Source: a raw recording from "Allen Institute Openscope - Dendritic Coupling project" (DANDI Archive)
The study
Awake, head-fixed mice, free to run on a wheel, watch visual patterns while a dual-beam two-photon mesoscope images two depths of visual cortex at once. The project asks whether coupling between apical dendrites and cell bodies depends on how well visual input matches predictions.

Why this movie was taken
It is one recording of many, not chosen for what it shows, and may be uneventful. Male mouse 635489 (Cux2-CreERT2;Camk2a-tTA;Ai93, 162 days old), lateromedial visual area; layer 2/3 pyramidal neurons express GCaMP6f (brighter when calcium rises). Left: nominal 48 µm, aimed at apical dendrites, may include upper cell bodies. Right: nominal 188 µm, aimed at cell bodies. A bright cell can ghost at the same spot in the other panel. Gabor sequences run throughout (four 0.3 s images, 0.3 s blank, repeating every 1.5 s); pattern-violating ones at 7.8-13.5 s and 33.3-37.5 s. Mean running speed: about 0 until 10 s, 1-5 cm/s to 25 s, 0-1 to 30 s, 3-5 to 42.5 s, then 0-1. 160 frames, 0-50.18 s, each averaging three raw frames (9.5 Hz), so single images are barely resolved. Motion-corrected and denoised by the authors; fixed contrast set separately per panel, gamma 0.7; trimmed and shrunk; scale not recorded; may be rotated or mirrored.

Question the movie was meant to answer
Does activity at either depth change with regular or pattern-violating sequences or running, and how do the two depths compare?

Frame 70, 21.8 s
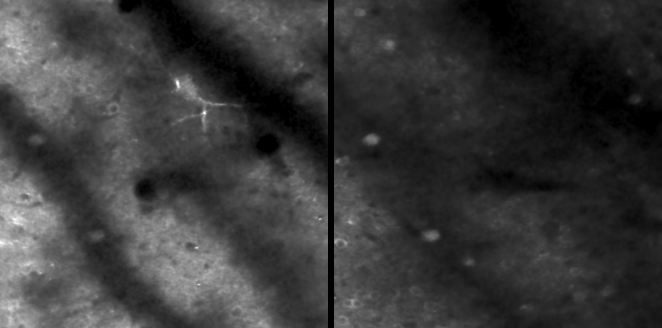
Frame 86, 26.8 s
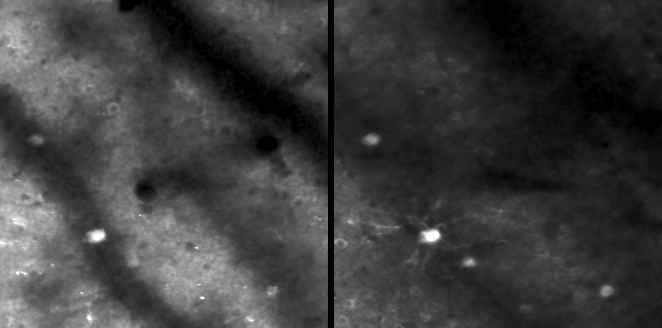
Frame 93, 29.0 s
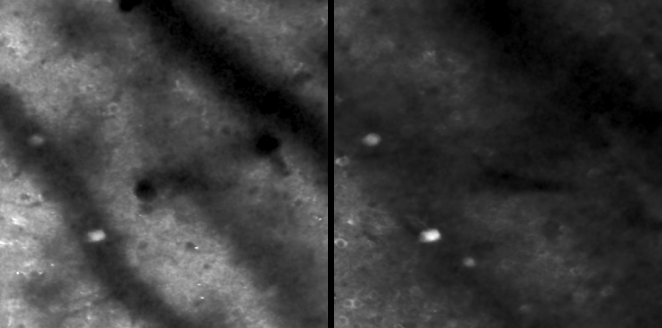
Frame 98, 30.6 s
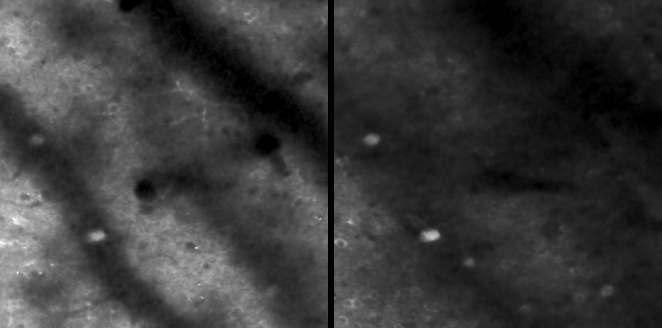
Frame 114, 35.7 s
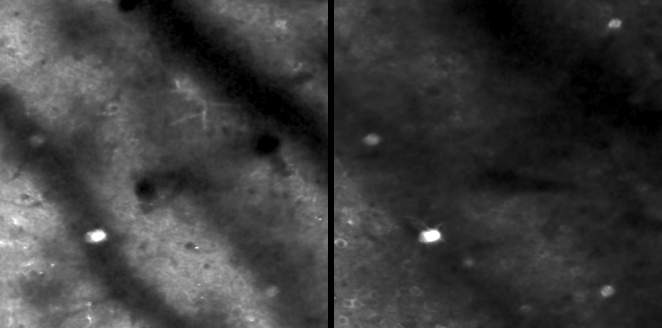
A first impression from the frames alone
Different parts of the apparent tuft take part in different events, and the oval glow grows late. The main branches are bright at 21.5, 32.8, 38.5 and 48.3 s, but the parts are not scaled together. The isolated spot below the branches is bright at 21.5, 32.8 and 48.3 s, not evident at 38.5 s and only a faint curved line at 43.6-44.2 s. The oval glow is modest at 21.5-38.5 s, then prominent at 43.6-50.2 s, outlasting the branches. Inference: calcium may invade the branches selectively, with the thick compartment joining more in later events, or two intertwined cells may be involved. A small axial shift is the main alternative, because the oval is blurred and may lie just outside the focal plane.

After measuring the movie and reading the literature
One dendrite, unevenly lit from event to event
In five large flashes of one branched dendrite in one mouse, the parts brighten together but in different proportions each time, and one blurred part is strongest in the last two; whether this is real local calcium variation or a small change of focus cannot be settled from this movie.

Three tests this claim needs could not be run: a z-stack, the undenoised native-rate file, and a trace of the arbor. A fourth, focus measured beside the arbor, came out partly against it. The cause is therefore untested.

What is seen: one branched dendrite in the superficial plane of one mouse lights up in five large events, and its parts do not keep fixed proportions. One pattern times one gain fails over seven parts, even allowing 15% extra error everywhere (p=2e-6). The distal right branch is strongest at 21.2 s, the upper-left process at 43.9-48.3 s, the spot relative to the left branch at 32.5 s. The oval relative to the down branch is 0.27, 0.27, 0.35, 0.51 and 0.51, highest in the last 2 of 5; at 21.2 and 48.3 s the branches match while the oval nearly doubles. It decays more slowly than the down branch in 5 of 5, so persistence is not only a late feature. The oval with the in-plane branches alone is compatible with a fixed pattern at 15% error (p=0.35), so its growth is the weaker half of the finding.

The same arbor appears on two other days. In rec_15984194 a process runs through the oval's place. There the linking segment is below detection in 1 of 2 events (-14±27) and present in the other (160±27), with the mouse still. The silent event is the smaller, and nearby texture differs between them. The movie of 161 days has no usable event; two other animals were not tested.

Focus: field-wide texture stays within about ±3% in event frames, and resting oval contrast rises 11% against about 90% for events. But beside the arbor texture drifts monotonically with event order, as does the oval. The drift points away from the plane in which the oval's segment is sharp, which should dim it, and no monotonic drift suits the spot. Focus is weakened, not excluded.

Processing: each frame averages three raw frames, so onset order is lost, but averaging should not alter ratios of summed signal. The authors' denoising could distort brief events unevenly or hide brief axial shifts. The excerpt limits the count to five events. Projections were used for display only.

Nearest known is PMC6821494, with local persistence after shared events in L2/3 neurons; PMC6974354 finds mostly uniform L5 tufts. The record does not report this and I found no dataset paper.

Verdict: uneven proportions are real in the supplied images; local calcium variation is the leading cause at about 42%. A modest result.

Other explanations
1) Focus change, about 25%. FOR: the oval is blurred. Field-wide texture coefficient tracks running (r=-0.61) and reaches about +0.05 by 46-50 s. Around the arbor, the coefficient on rec_15984218's plane goes 0.054, 0.030, -0.006, -0.026, -0.050 before the five events, monotonic like the oval ratio; in rec_15984194 pre-event local texture correlates 0.878 between the two events, against 0.924 and 0.912 before/after a single event (longer lag too). AGAINST: the first drift is away from the plane where the oval's segment is in focus, so it should dim it; resting contrast rises 11%; no monotonic change suits the spot (rho -0.50 with order); event-frame field-wide coefficients stay within about ±3% and do not rank with oval or spot (rho 0.30). That measure excludes the arbor's surroundings, and its injection control is linear by construction: no micrometre calibration, no power for brief shifts hidden by denoising.
2) Second dendrite or structure in the oval, about 18%. FOR: slow, delayed, lower correlation; slow-copy model leaves +126 at 48.3 s, -53 at 21 s. AGAINST: continuous process; no clean oval-only event; does not explain spot, distal right or upper-left.
3) Event size/threshold or slow kinetics of a thick segment, contributory. The silent-segment event of rec_15984194 is the smaller of two; but in the main movie oval/down does not rank with down amplitude (rho -0.10).
4) Uneven reconstruction of brief events by the authors' denoiser, about 15%; untestable here.
5) Ghost, display scaling, saturation: rejected.

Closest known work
Nearest: PMC6821494 (passages read), motor cortex L2/3 and L5 dendrites: most transients coincide with global events, local modulation of their amplitude is said not to be precluded, and a supplementary caption describes branch-specific persistence after multi-branch events in a L2/3 neuron. Same: shared events, one part outlasting others. Differs: motor cortex, motion handled by contiguous imaging. Left as new: only that it is LM and that the linking segment of one arbor was below detection in one event and present in another.
PMC6974354 (passages read): V1 L5 tufts, sibling r=0.92, about 3% branch-specific events, small ones; no effect of running. This speaks for mostly uniform tufts and against a running effect.
PMC8979587 (passages read): L2/3 branches where backpropagating spikes fail to raise calcium while sister branches succeed; a property of particular branches, not event-to-event variation.
PMC7318612 (passages read): axial motion in running mice changes small-ROI brightness over a few micrometres; the main rival.
PMC10860604, PMC10192216 (passages read): sister dataset, see above.

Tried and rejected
Texture principal components as focus measure: dominated by slow smooth modes. Branch width: similar across the five events, but centroids shift. Slow-kinetics model of the oval: best R2 0.72. Oval-only events in rec_15984218: neuropil dominates. Running as the cause: oval/down v speed rho -0.60, n=5, not usable; rec_15984194 varies at zero speed. Event size as the cause in the main movie: rho -0.10 with down amplitude. Onset order: not resolvable at 0.3 s. Pattern violations: all five large events lie outside the blocks 7.8-13.5 and 33.3-37.5 s, too few to test. Earlier claim that slow drift is a poor explanation: narrowed after the local test in a check.

